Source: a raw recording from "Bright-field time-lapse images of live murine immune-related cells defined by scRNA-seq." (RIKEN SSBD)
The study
Single live mouse cells were filmed in bright field, then isolated by an automated cell picker and profiled by single-cell RNA sequencing, which gave each cell its type. One set covers three cell lines (T cell, leukemia, hematopoietic progenitor); the other covers primary peripheral blood mononuclear cells (CD4+ T, CD8+ T and B cells).

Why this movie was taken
It is one of many recordings that pair a live cell's appearance over time with its sequenced type; it was not chosen for any event and may be uneventful. This cell was typed as a primary B cell. No treatment, stimulus or control is recorded; medium, temperature and substrate are unknown. Single greyscale panel, transmitted light, one focal plane, Nikon Ti2-E, 20x objective. There is no reporter: brightness is optical contrast and depends on focus. 30 frames, 1 min apart, 0 to 29 min. The field is a 32 x 32 µm crop, enlarged 4x (0.08 µm per pixel as shown; original 0.32 µm), with fixed contrast and no frames dropped or averaged. The crop appears to be re-centred on the cell in each frame (inferred), so travel across the dish cannot be read. Any other cell in view is of unknown type.

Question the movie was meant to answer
What do the outline, size, surface and internal texture of this B cell look like over 29 min, and do they change?

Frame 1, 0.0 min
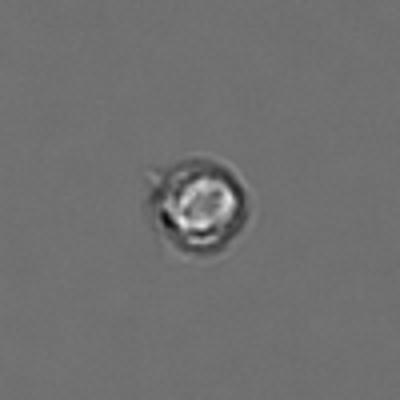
This primary mouse B cell from blood is most likely a small, resting lymphocyte. In such cells a large nucleus packed with condensed chromatin fills most of the volume, leaving a thin rim of cytoplasm with a few mitochondria and little secretory membrane. Beneath the plasma membrane, an actin cortex tied to it by ezrin-family linkers and tensioned by myosin II holds the cell round and supports short microvilli. Circulating B cells stay in this compact form until chemokine, adhesion or antigen signals make them polarise, spread or grow. No stimulus is recorded here, so the movie probes how steady the unprompted cell is over half an hour, in the same cell whose transcripts were later read.

At the start the cell is compact and nearly round, about 7 µm across, as expected for an unactivated B cell, with no broad lamellipodium or trailing uropod. Its surface is not uniform: on one side a fine projection about 1 µm long stands out beside a small bump and a very dense spot at the margin. This could be a microvillus-like protrusion or small bleb, or adhering debris; later frames may separate these. The bright inner ring probably marks the nuclear region, but focus and refraction at the cell's curved surface also shape it.

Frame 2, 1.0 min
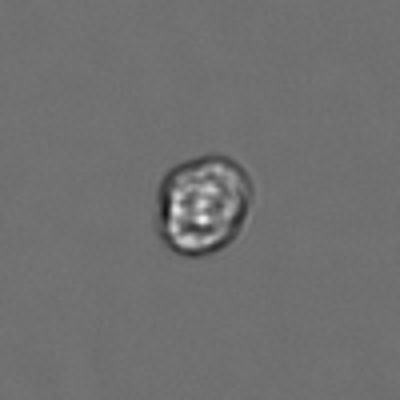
The B cell has probably reshaped its cortex modestly, since its outline has gone from nearly round to a blunt oval of roughly 7 by 8 µm, with one shallowly indented side and a small step in the margin opposite. Lymphocytes turn over cortical actin in seconds to tens of seconds, so local differences in myosin II tension or membrane attachment could do this within a minute. A loosely attached cell could also roll and show a less round profile. There is no lamellipodium or uropod, so this is not polarisation for migration.

The fine projection and bump are no longer visible; retraction, rotation out of the focal plane or loss of debris would all fit. The single bright inner ring has given way to speckles while the margin has sharpened, which suggests a focus change more than rearranged chromatin or organelles. That weakens my earlier reading of the ring as the nuclear region.

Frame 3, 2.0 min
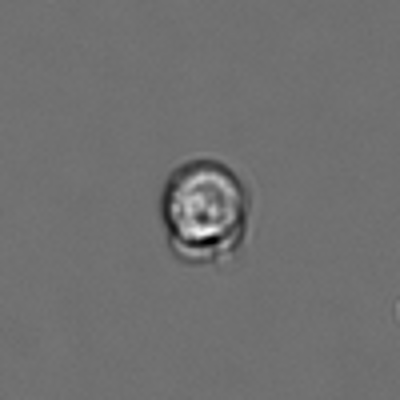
The B cell has pushed out a broad, pale protrusion on one side within a minute, so its cortex is actively remodelling. The protrusion forms a crescent about 1.4 µm deep, with a smaller lobe and a faint bump beside it, while the body behind it has become a compact round of roughly 6.5 by 7 µm. Blebbing is the likeliest explanation: myosin II tension raises pressure, the membrane peels off a weakly attached stretch of cortex, and cytosol fills the gap faster than organelles can. The crescent's low internal contrast and the dense boundary at its base fit that, with the boundary possibly marking the old cortex. A thin actin-driven lamella or ruffle remains possible, since actin cannot be seen here.

This one-sided asymmetry could be early polarisation, but one frame does not establish a front. Rolling alone now explains the changing outline poorly, and my picture of a quiet, resting surface looks too simple.

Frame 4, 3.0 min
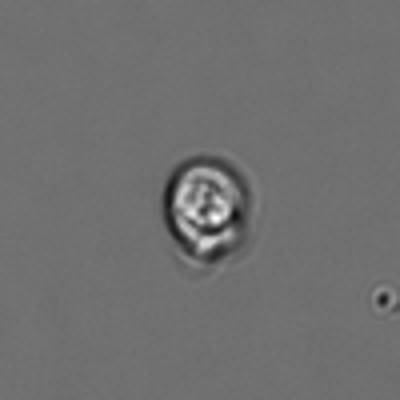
The B cell has kept its one-sided protrusion and built it into the body. What was a thin crescent with a separate lobe is now a blunt cap about 2 µm deep, enclosed by a thick, dense margin that runs smoothly into the rest of the outline, so the cell is egg-shaped at about 7 by 8.5 µm. If it began as a bleb, cytoplasm has probably filled it while actin and myosin II rebuilt a cortex beneath its membrane. In other cells this takes tens of seconds to a minute or two. A change in height or focus could also thicken the margin.

The dense arc between body and cap has persisted, which makes the edge of the nucleus a better guess than the old cortex I proposed, since a cortex stranded behind a bleb usually disassembles. Cytoplasm would then be pooling on one side of an off-centre nucleus, strengthening the case for early polarisation. Front and rear cannot be assigned without reliable travel.

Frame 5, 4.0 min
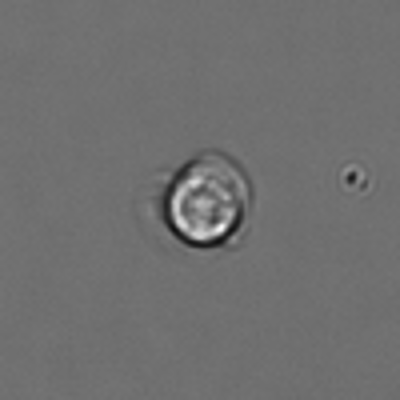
The B cell no longer has its cap where it was, and now carries a pale crescent about 1.5 µm deep on nearly the opposite side, while the old cap side is almost smoothly rounded. The simplest reading is that actomyosin beneath the cap contracted and drew it in while a weak patch of cortex gave way elsewhere. In other cells, blebs expand for 10–30 seconds and retract over a minute or two (PMC4632591), so one could be exchanged for another between frames. The new crescent's thin margin and low contrast fit cytosol under freshly detached membrane, though a thin lamella would look similar. A still fainter veil, up to about 2 µm deep, borders another flank beside a trace of a projection, so the surface is active at two sites and at least one thin sheet is likely.

Rolling, which I discounted, deserves another look: a nearby particle pair shifted about 10 µm relative to the cell with its orientation kept. If that pair is stuck to the dish, the cell travelled that far and could have turned the same cap around. Such a shift need not mean crawling, since another B cell of this set stayed smooth and round while a speck shifted 5–10 µm per minute relative to it.

Either way, my case for early polarisation weakens, since no protrusion axis has lasted.

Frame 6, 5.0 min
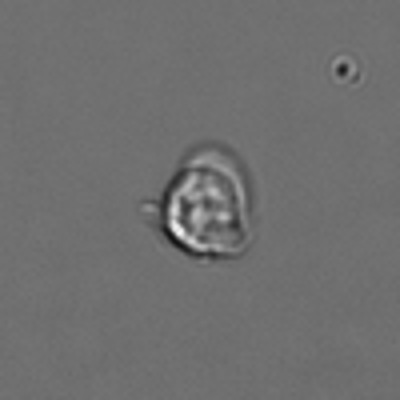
The B cell has enlarged its pale crescent on the same side, from about 1.5 to 2 µm deep, stretching to roughly 7 by 9 µm. A dense boundary now separates crescent from body, while the adjoining flank has flattened and ends in a blunt corner. Myosin II contraction of the body probably keeps pushing cytosol into the weakly supported region, though actin-driven lamella growth is possible. A bleb that sealed and retracted quickly would have shrunk by now, but one could also have been replaced between frames.

On a side flank, a fine projection about 1.7 µm long is clear where only a faint trace was visible before, perhaps a microvillus or a membrane tether.

The particle pair has shifted another 9 µm or so relative to the cell. If it is fixed to the dish, the cell moved away from its crescent, which would then be trailing; drift of either remains possible. Rolling that far should have turned the crescent by over a third of a turn, so rolling now fits poorly.

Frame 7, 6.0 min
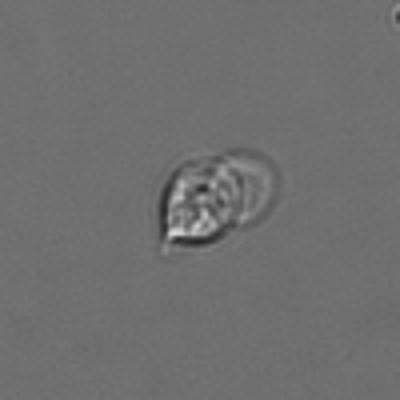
The B cell now looks polarised: it has stretched to about 11 by 6.5 µm, with a broad, clear protrusion at one end and a pointed rear-like pole with a 1 µm thread at the other. In migrating lymphocytes, actin polymerisation or blebbing advances the front while RhoA-driven myosin II squeezes the rear, and something similar is probably happening here. The protrusion has deepened to about 3 µm and lacks the body's granular texture, so it is thin or organelle-poor. Faint arcs inside it could be ruffles or successive cortical layers left by repeated blebbing.

The tapering cannot come from turning alone, though the cell may have rotated partly. The thread could be a retraction fibre or adhesive tether. This revives the early polarisation I had played down at 4 min.

The particle receded another 6 µm, roughly toward the protrusion's side. If it is fixed, the cell moved pointed end first; if fluid carried it, flow could also be stretching a tethered cell.

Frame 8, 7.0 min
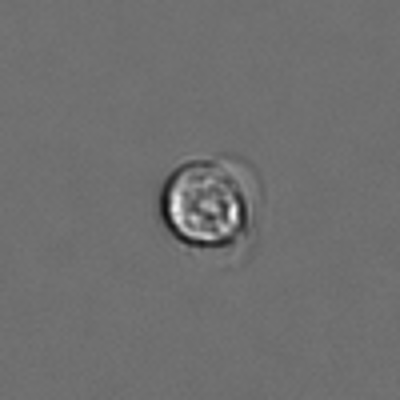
The B cell has given up its elongated shape within a minute: the pointed pole has rounded off, its thread is gone, and the body is again a compact round of about 7 µm. Cortical myosin II tension probably pulled it round once whatever held or squeezed that pole let go, such as an adhesive tether detaching. An elongated cell tipping partly on end could look similar, with its protrusion foreshortened or hidden beneath.

The protrusion has shrunk from about 3 µm to a very faint crescent roughly 1.5 µm deep on the same side, and another faint veil lies further round the flank. Such low contrast suggests thin, sheet-like lamellae more than a plump, refractile bleb, although either lying out of focus would also look pale.

The polarised shape I described at 6 min was therefore brief, but the protruding side has persisted since 4 min, so some front–rear bias may remain. With the particle out of view, travel cannot be judged.

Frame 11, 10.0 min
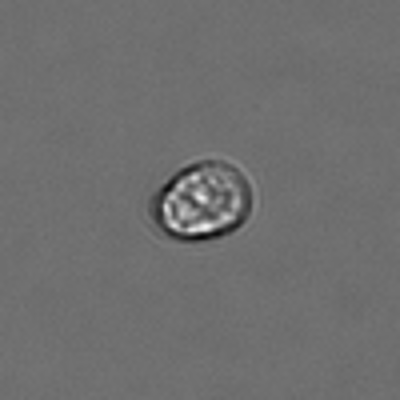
The B cell keeps cycling between polarised and round shapes without holding one axis. At 8 min it was a teardrop with faint veils up to about 2 µm wide at the blunt end and around the pointed end. By 9 min it had rounded to about 7 µm, the veils were gone and a fine projection about 2.5 µm long lay obliquely against one flank. Now it is an egg of roughly 8 by 6.3 µm with only a small pale bump at its narrow end.

Actin probably pushes out thin lamellae at several sites while myosin II tension repeatedly draws the cell round. Pale veils at both ends fit actin-driven sheets better than one bleb, and the projection could be such a sheet seen edge-on, or a microvillus. They also weaken the lasting front–rear bias I suggested at 7 min. Tumbling may contribute, since the internal speckles cannot be followed between frames. The body's projected area changes little, so this looks like reshaping, not growth.

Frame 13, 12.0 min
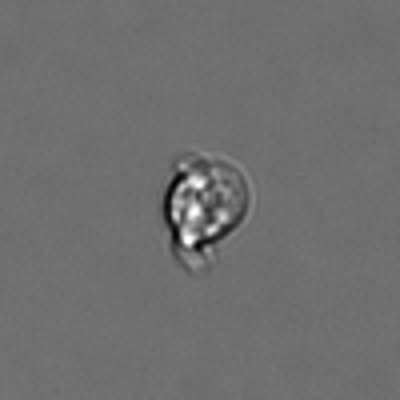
The B cell has pushed out a distinct appendage and kept it for at least two frames, while its body tapers toward the base. The appendage appeared within one minute beside the earlier narrow end, about 2 µm long. By 12 min it is no longer but paler, so extension was fast and then stalled, thinned or left focus. Its straight edge and angular tip fit an actin-supported lamella or ruffle better than a pressure-rounded bleb. A uropod, the myosin II-squeezed rear of migrating lymphocytes, is also possible, but travel cannot be read to test that.

The body's bright granules now lie mostly in the half nearest the appendage and at its neck, while the far half is smoother and paler. Organelles may be gathering on one side of an off-centre nucleus, though tilt or focus could produce the same contrast. By 12 min a second, roughly 1 µm lobe has emerged on nearly the opposite side, so the cortex is still active at several sites and no single front is established.

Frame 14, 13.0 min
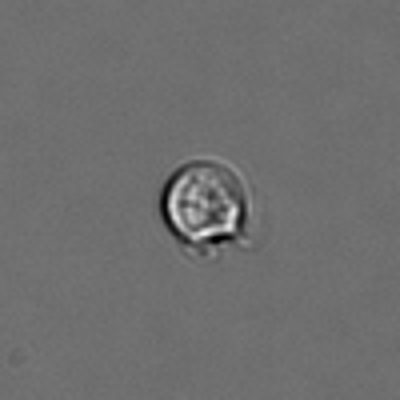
The B cell has pulled in most of its appendage and lost its tapered neck within a minute, returning to a compact body of about 7 µm. Cortical myosin II probably drew the neck back as its actin support disassembled, although a tilt could foreshorten it. The small opposite lobe has also gone, leaving a smooth margin there.

The rounding is incomplete: next to the former appendage base, the body has a flattened, slightly concave face about 3.5 µm long. A faint lobe roughly 1 µm deep and a short projection remain near its two ends. Local contraction could have drawn this face inward, or a thin, nearly invisible lamella could still extend beyond it, as the dense boundary beside the crescent at 5 min might suggest.

The bright granules are no longer concentrated near the appendage, and a bright inner rim has returned. Turning or a focus change could explain that, which weakens my suggestion at 12 min that organelles were gathering on one side.

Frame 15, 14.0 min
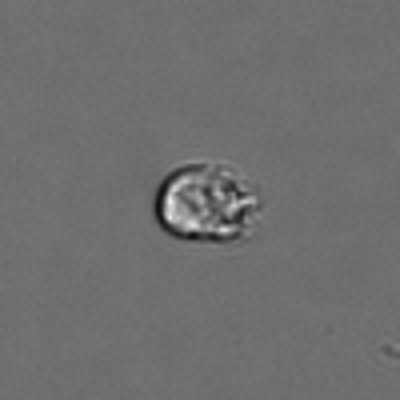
The B cell has polarised again within a minute, with one smooth, rounded end and one ragged, folded end. It has stretched from about 7 µm across to roughly 8.5 by 6 µm, with little change in projected area, so it has redistributed its volume rather than grown. At the ragged end, a short ridge or finger about 1.5 µm long stands between two dense notches, and the usual sharp margin is broken up. Actin-driven ruffles folding upward would look like this. So would membrane crumpling as myosin II contracts a rear, and without readable travel I cannot choose between front and rear.

The smooth end has no visible protrusion, so its cortex is probably holding the membrane evenly there. Its thick, dense margin is not evidence of tension, because uneven illumination darkens that side in nearly every frame. The indented face seen at 13 min is gone as such. The ragged end lies near one edge of where it was, so the same active patch may have been reworked, although a partial turn could also have brought another region into profile. The rounding at 13 min was therefore only a brief pause.

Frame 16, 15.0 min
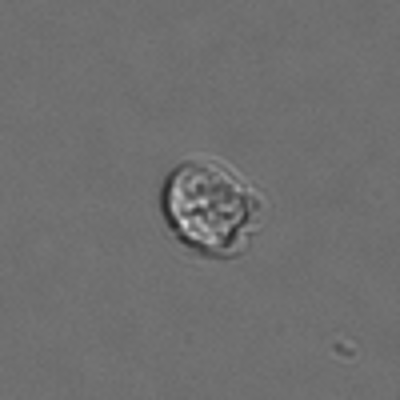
The B cell has replaced its ragged, folded end with two pale lobes on the same side, within a minute. The larger is about 1.5 µm deep and the smaller lies beside it across a notch, while a thin veil borders the neighbouring flank. The granular body has rounded to about 7 µm, and a dense boundary separates it from the lobes. Actin-driven lamellae unfolding from the ruffled patch would explain the broad, organelle-poor lobes. Two adjacent blebs filled with cytosol, separated by a better-anchored strip of cortex, could look much the same.

The opposite end has stayed smooth and free of protrusions, so this asymmetry has outlasted a body-shape change. A particle, probably the one at the field edge a minute ago, now lies about 4 µm closer on the lobed side. If it is fixed to the dish, the cell moved lobes first, which would suit a protruding front better than the contracting rear I considered at 14 min. That support is weak, because passive displacement of the cell could bring the same result, and at 5 min the same reasoning made the crescent trail.

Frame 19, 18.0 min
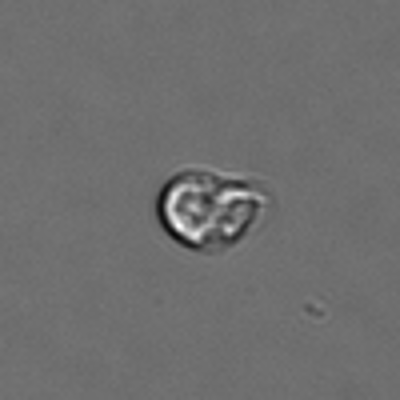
The B cell keeps remaking one active region, probably with a thin actin-driven sheet repeatedly spread and folded there. At 16 min the body had rounded to about 7 µm, and a pale, fan-shaped veil about 2 µm deep flanked a bright rod nearly 3 µm long. One lamella folded edge-on would explain both, so the earlier fine projections may be similar folds. By 17 min only a short, ragged stub remained. Now a bright ridge runs from mid-body to a pointed tip, and an indentation sets a round part apart from an angular one. Myosin II could be furrowing the cell, or a ruffle may be folding over its top; division is unlikely within a minute.

The particle and a faint speck keep their spacing while shifting together about 4 µm relative to the cell. If both are fixed to the dish, the cell moved first toward the veil, then toward the pointed tip, with its smooth side trailing. This agrees with a protruding front but does not establish crawling. A smooth, round B cell elsewhere in this set moves past debris as fast, so drift or rolling could carry this cell too.

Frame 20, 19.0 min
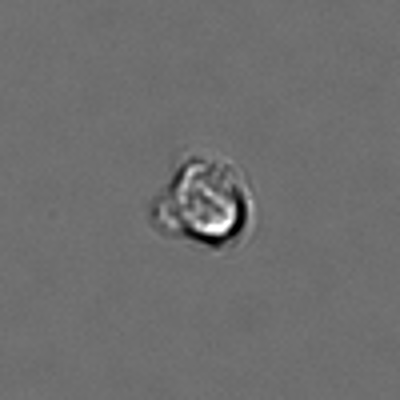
The B cell has lost its pointed tip within a minute and now carries a separate knob about 2 µm long on what had been its smooth side. The tip probably retracted under myosin II tension while a weak patch of cortex gave way across the cell. Alternatively, the cell turned by nearly half while its angular part shrank into the knob.

The knob has a constricted base and holds bright granules, so cytoplasm has probably entered it. That fits a myosin II-squeezed, uropod-like lobe or a filled bleb better than a thin lamella. The deep indentation at 18 min is gone in that form, consistent with transient folding or contraction.

The faint speck has shifted about 11 µm relative to the cell. The particle's earlier spacing from it would put the particle within the cell's outline, where it may add to the internal streaks. If both are fixed to the dish, the cell moved over the particle, broadly toward the old tip's side, leaving the knob on its rear half. That suits a uropod, but passive rolling would fit too and could itself have rearranged the surface. The unusually dense border away from the knob may reflect tilt or height as much as cortex.

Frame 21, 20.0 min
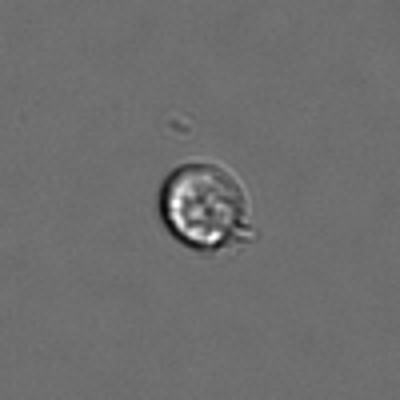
The B cell has drawn itself back into a smooth, nearly round body of about 7 µm within a minute, probably because cortical myosin II tension pulled in the granule-filled knob and evened out the surface. The pointed corner has also gone, and one slender process about 1.6 µm long now projects from a different flank. Its narrow, parallel edges and lack of visible granules fit a folded actin sheet or a small protrusion better than the same filled knob, although a stretched remnant is possible. Beside the process, a pale rim may be organelle-poor cytoplasm or a thin lamella.

The particle has reappeared about 3 µm from the cell, at its old spacing from the faint speck, after a further shift of about 8 µm. Both are therefore probably fixed to the dish, and the cell has passed across the particle's position without dislodging it. That makes real displacement of the cell likely, roughly toward the side bearing the new process. It does not show how the cell moved: crawling, or being carried and rolled over the dish, would both do this, and a roll would also help explain why the knob and the process lie on different flanks.

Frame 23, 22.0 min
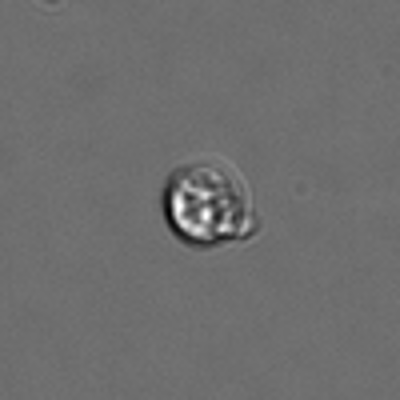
The B cell has kept one layout through three successive frames, so its surface is briefly steadier. One side stays smooth, while the slender process opposite it shortens to a pale triangular stub by 21 min, then becomes a blunt, broad-based lobe little more than 1 µm long. A folded actin sheet reopening, or cytoplasm pushed in by myosin II, could do this. Along the neighbouring flank, a pale rim now borders the granular body, probably a thin lamella or organelle-poor cytoplasm, although an optical halo contributes.

The particle recedes about 5 µm, then nearly 10 µm, and in the second minute a faint speck shifts almost equally. If both are fixed to the dish, as the constant spacing at 20 min suggested, the cell moved roughly lobe first with its smooth side trailing. Naive B cells crawl at about 8 µm per minute in lymph node follicles (PMC9627044), so the pace alone would suit active migration under this protruding side. Passive displacement can be just as fast here, however, and no chemokine is recorded that would drive crawling. The sharper internal speckles probably reflect focus or cell height.

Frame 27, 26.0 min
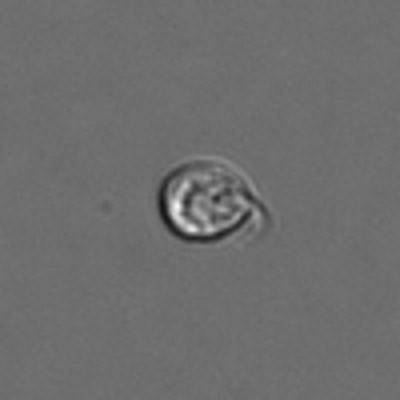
The B cell is still remaking its active end in pulses rather than holding one steady front. By 23 min the blunt lobe has given way to a pale fan about 2 µm long with a dense edge, emerging further round the margin. By 24 min only a 1 µm bump remains on that side, and by 25 min the body is a smooth oval of about 7.5 by 6.5 µm with no clear protrusion. Now it tapers to a curved thread roughly 2 µm long, with a faint veil beside it. That pairing fits a thin actin sheet folding along its edge, probably extended, then withdrawn and rebuilt within a minute or two, though a tether with trailing membrane could look similar.

A faint speck shifts about 7 µm up to 23 min, and a speck shifts about 10 µm, then 3 µm, over the last two minutes. If they are fixed to the dish, the cell moved roughly toward the side bearing first the fan, then the bump, and now the thread and veil. The repeated match would suit a protruding front. The direction hardly changes, though, and continued without a clear protrusion after 25 min, so steady passive drift explains it as well.

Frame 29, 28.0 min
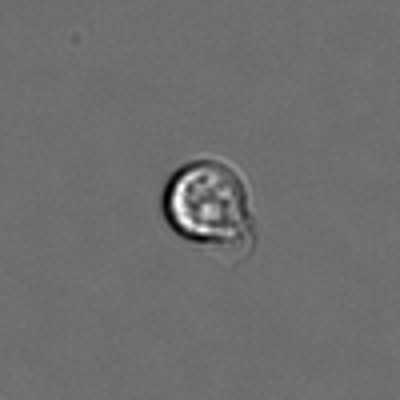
The B cell has gone through another cycle of rounding and re-protrusion, and the broad sheet it has now spread resembles a lamellipodium. By 27 min the thread and veil are gone and the body is a compact round of about 7 µm, with only a 1 µm bump on another flank. Myosin II tension probably drew it in, though folding beneath the body could also hide a sheet. A minute later the bump has gone, and a pale, granule-free veil about 2 µm deep and 4 µm wide fans out near the earlier thread's side. Branched actin growth best explains so flat a sheet, although a very thin bleb is possible.

The speck shifts about 8 µm, then 5–6 µm. If it is fixed to the dish, the cell's second step closely matches the veil's direction, while the first matched neither thread nor bump. A sizeable step with no matching protrusion argues against every shift being driven by a visible front, so part of this travel is probably passive. Even so, most protrusions since 13 min have returned to the same broad sector, with the knob at 19 min and the bump at 27 min as exceptions, so the cortex may keep a loose bias without a stable front.

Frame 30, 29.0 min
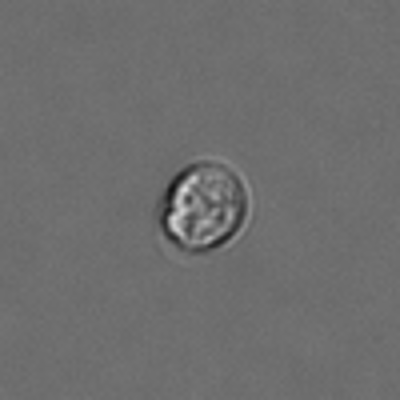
The B cell ends the movie still moving its protrusive activity around the margin rather than settling on one front. The broad veil of a minute ago has gone, leaving a smooth, dense margin there. A fainter veil, little more than 1 µm deep, now borders the body roughly a quarter-turn away. Actin probably disassembled at the first site and regrew at the second, although a turning cell could have carried a shrinking sheet round.

Beside the new veil, a sharp notch and a shallower dent set off a low lobe about 2.5 µm wide in what was thick, even margin. Local myosin II contraction or a ruffle folding inward could make them. With the speck out of view, this shift cannot be tied to a change in travel.

The body is a blunt oval of about 7.5 by 6.5 µm, close to its starting size. Over 29 min the cell has therefore repeatedly remodelled its surface without evident growth, so the quiet, resting outline I expected at the start was wrong. Its internal speckles vary too much with focus and rotation to show organelle rearrangement.

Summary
A B lymphocyte's shape is set by its actin cortex: myosin II tension rounds the cell, while local actin growth or cortical weakening lets protrusions out around a large nucleus. This cell began compact and nearly round, about 7 µm across (0 min), then put out a pale crescent (2 min) that became a blunt cap (3 min). A crescent on nearly the opposite side followed and deepened (4–5 min). The cell stretched to about 11 by 6.5 µm (6 min) and was round again a minute later. Further cycles produced an appendage (11–12 min), a folded end (14 min), paired lobes (15 min), a fan and rod (16 min), a granule-filled knob (19 min) and a broad veil (28 min). Rounder shapes came between, including 13, 20 and 27 min. Thin actin sheets probably made most of the pale protrusions, with some blebs possible. A particle and a speck kept their spacing from 15 to 20 min while the cell passed across the particle, so the cell probably did move over the dish. Crawling is not shown, because another B cell of this set that stayed smooth and round moved past debris just as fast (5–10 µm per minute). The cell ended as a blunt oval near its starting size.

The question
The movie answers this partly. It shows clearly that outline and surface change, often within a minute: compare the round cell at 0 min with the crescent and fine projection at 5 min, the indented face at 13 min, the granule-filled knob at 19 min and the notched oval at 29 min. The main body mostly stays 6–8 µm across, so growth is not evident, although cell height and volume are unmeasured. One side's margin looks thick and dense in nearly every frame, and in other cells too, so it is uneven illumination and not a feature of the cortex. The internal texture is granular and its speckles vary, but focus and rotation prevent tracking of the nucleus or organelles. One-minute sampling also hides how protrusions form. One cell cannot represent all B cells: of three others viewed from this set, two stayed largely smooth and round while one reshaped as vigorously.

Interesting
1. Pale veils and fine projections often appear together or follow one another (8–9, 16, 26 min). The projections may be lamellae folded edge-on rather than microvilli or tethers. My confidence is moderate to low. Imaging a membrane dye and an F-actin reporter in 3D every few seconds could distinguish them; Arp2/3 inhibition should reduce branched-actin sheets.

2. The cell repeatedly polarises and rounds without a stable front, yet from 13 to 28 min most protrusions returned to one broad sector, roughly the side the cell moved toward. It may have a loose internal bias, or passive rolling and drift may set both. I am confident of the shape cycling, less so of its cause. Uncropped tracking beside dish-fixed beads, with round neighbours as drift controls, would test crawling, and a CXCL13 or CXCL12 gradient would test whether a cue stabilises the front.

3. The knob at 19 min holds granules, unlike the pale veils, and is gone a minute later. It lies on the rear half relative to the cell's probable movement, so it could be a uropod-like lobe, or else a filled bleb; my confidence is low. Imaging myosin II, phosphorylated ezrin-family proteins and mitochondria could separate these, with ROCK inhibition testing whether contraction drives it.

